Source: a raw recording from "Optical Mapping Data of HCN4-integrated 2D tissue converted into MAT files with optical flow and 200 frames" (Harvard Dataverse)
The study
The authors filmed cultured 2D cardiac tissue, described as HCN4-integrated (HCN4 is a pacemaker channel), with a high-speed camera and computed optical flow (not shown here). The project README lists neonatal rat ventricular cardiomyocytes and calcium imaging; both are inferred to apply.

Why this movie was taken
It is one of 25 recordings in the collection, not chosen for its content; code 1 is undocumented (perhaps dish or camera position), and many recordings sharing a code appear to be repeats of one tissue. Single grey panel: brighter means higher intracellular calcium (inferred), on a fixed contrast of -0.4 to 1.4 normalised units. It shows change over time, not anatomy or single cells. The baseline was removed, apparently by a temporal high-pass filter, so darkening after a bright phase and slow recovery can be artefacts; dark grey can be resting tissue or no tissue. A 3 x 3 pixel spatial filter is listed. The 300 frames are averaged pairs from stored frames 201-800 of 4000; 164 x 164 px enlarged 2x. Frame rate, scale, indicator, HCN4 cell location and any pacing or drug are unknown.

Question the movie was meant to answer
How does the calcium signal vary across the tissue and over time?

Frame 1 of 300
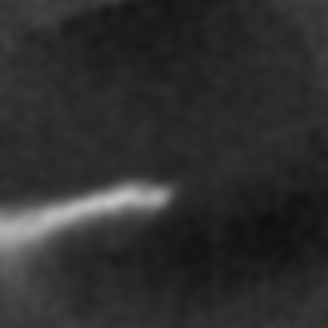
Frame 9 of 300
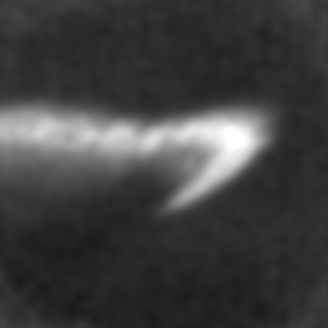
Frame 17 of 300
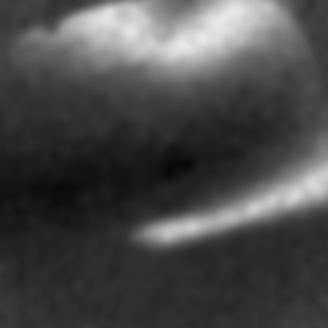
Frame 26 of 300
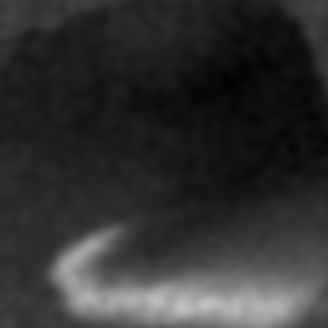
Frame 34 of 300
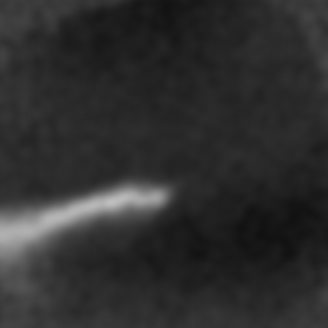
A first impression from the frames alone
The line-shaped rotor core stays in place for nine circuits. Seen: at matched phases (frames 1, 34, 300; frames 9, 274; frames 245, 278) the free end, tip kink and hook fall on almost the same cells, with about 33 frames per circuit. Known: linear cores can be purely functional, but a free rotor often drifts or precesses, whereas one pinned to poor coupling, a scar or fibre direction does not. Inference: something fixed probably holds the line. Unchanging wave dynamics, or confinement by the rims, could also keep it still. If functional block alone holds it, this is an unusually stationary linear core.

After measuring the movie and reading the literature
Circling heart wave's line centre stays still
In a sheet of cultured heart tissue, a calcium wave circles the same short line nine times without measurable drift; the cause could not be tested in that sheet, but in one other sheet filmed twice the line lay in two different places and the blocked cells of each recording fired at near-normal strength in the other.

What holds this line still could not be tested in this movie: 1212 registers with none of the three other movies, so its core cells were never seen with the wave elsewhere. Only 600 of 4000 stored frames were available.

The observation itself is right. A single wave circulates round one oblique line. A phase singularity of one sign was found in all 300 frames, tracing each turn a narrow ellipse about 19 px long and 6 px wide. Over nine of nine turns its centre stays within 0.5 px. Fitted drift is about 0.02 px per turn, within two standard errors of zero, and the tracker recovered a planted drift of 0.3. Along the line the signal falls to a fifth of the sheet's median and splits into two small deflections, one per bank, the classical sign of block.

The inference that something fixed probably holds the line is not supported. Line-like cores occur in all three other movies, and the two tracked are nearly as still, though 1217 wanders about 1 px. Recordings 1217 and 1233 are one tissue in one position (texture correlation 0.82, null maximum 0.18), yet their cores lie 35 px apart. All 168 core pixels of 1217 exceed 70% of median amplitude in 1233, and all 37 of 1233 do so in 1217. Delay across each line falls from 0.4 of a cycle to at most 0.035. In that one tissue, a line that looks pinned for ten turns is made of cells able to conduct.

Direction seems to matter. In three of three single-rotor movies waves run fastest near the core axis and slowest across it. Comparing the same pixels in 1217 and 1233 gives a fast/slow ratio of 3.3-3.5 with a fast axis at 45-48 degrees. That anisotropy orients the line is my inference; cell alignment was not imaged.

Several measurements go the other way. The cores lie 6-18 degrees off that axis. Waves are about 1.45 times faster in 1233 and the period shorter, so changed conditions might have relieved block. Conduction at the former 1217 core is slower than elsewhere in 1233, and a weak spot persists beside it. Mild heterogeneity may therefore help to place a core.

The dataset has no paper. The nearest result is in HL1-6 monolayers: cores are lines of functional block, fixed during a recording, and re-entry never returned to its old site. What is left as new is a case in one larger anisotropic sheet with both core sites checked. The modest lesson is that stationarity alone is not evidence of pinning.

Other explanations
(a) Mild fixed heterogeneity attracting or tethering a functional core without itself blocking: about 20%. For: the persistent weak spot beside the 1217 core, and slow conduction there; the weaker lower half of 1212. Against: the core of the same tissue sat elsewhere in 1233. Needs re-induction or pacing; not available.

(b) Fixed poor coupling, scar or fibroblast line under 1212's core: about 12%. For: very low amplitude, sub-pixel stationarity. Against: the same signs occur in 1217/1233, whose core cells fire near-normally in the sister recording. Not excluded for 1212.

(c) Confinement by the rims: about 3% alone. One tissue held cores at two places within one rim, so the rim does not dictate a single position (inference).

(d) Processing artefact: below 1%. It could deepen the dark phase and mix the two banks' light, so how weakly core cells fire is unresolved, but timing on the two banks is independent of amplitude scaling.

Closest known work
Nearest: PMC6004038 (opened), HL1-6 atrial-line monolayers. SAME: cores are lines or groups of cells in functional block, fixed for the duration of the recording; after stop and restart none of the re-entries returned to its original location. DIFFERS: round cells, no macroscopic anisotropy, microscopic cores, deliberate stop/restart. LEFT AS NEW: one larger anisotropic sheet in which both core sites are shown to conduct in the sister recording, with a same-pixel measure of the fast axis.

PMC8494009 (opened): linear-core rotors as phase-defect/conduction-block lines in simulations and rabbit hearts. Same kind of line; in the passages read, no relocation test in one culture.

PMC4452796 (opened): spontaneous neonatal rat re-entry with a highly stable 255 ms period and a compact 0.31 mm2 core. No line core or relocation in the passages read.

PMC6195347 (opened): stable spiral cores dragged by light in rat atrial monolayers; functional and pinned states interconvert. Differs: imposed control.

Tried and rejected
Registering 1212 or 1211 onto 1217/1233 by rotation, flip and shift: best correlations 0.38 or less, unrelated transforms scoring almost equally; unrotated correlation within or near the null. Global slowness-tensor fit: non-positive eigenvalues, discarded. Texture orientation as fibre proxy: 26 deg in 1212, near the 31 deg core, but coherence 0.10-0.17 with 62 and 90 deg in the other two, not relied on. Singularity tracking in 1211: too many spurious points. Stored frames outside 201-800 unavailable.

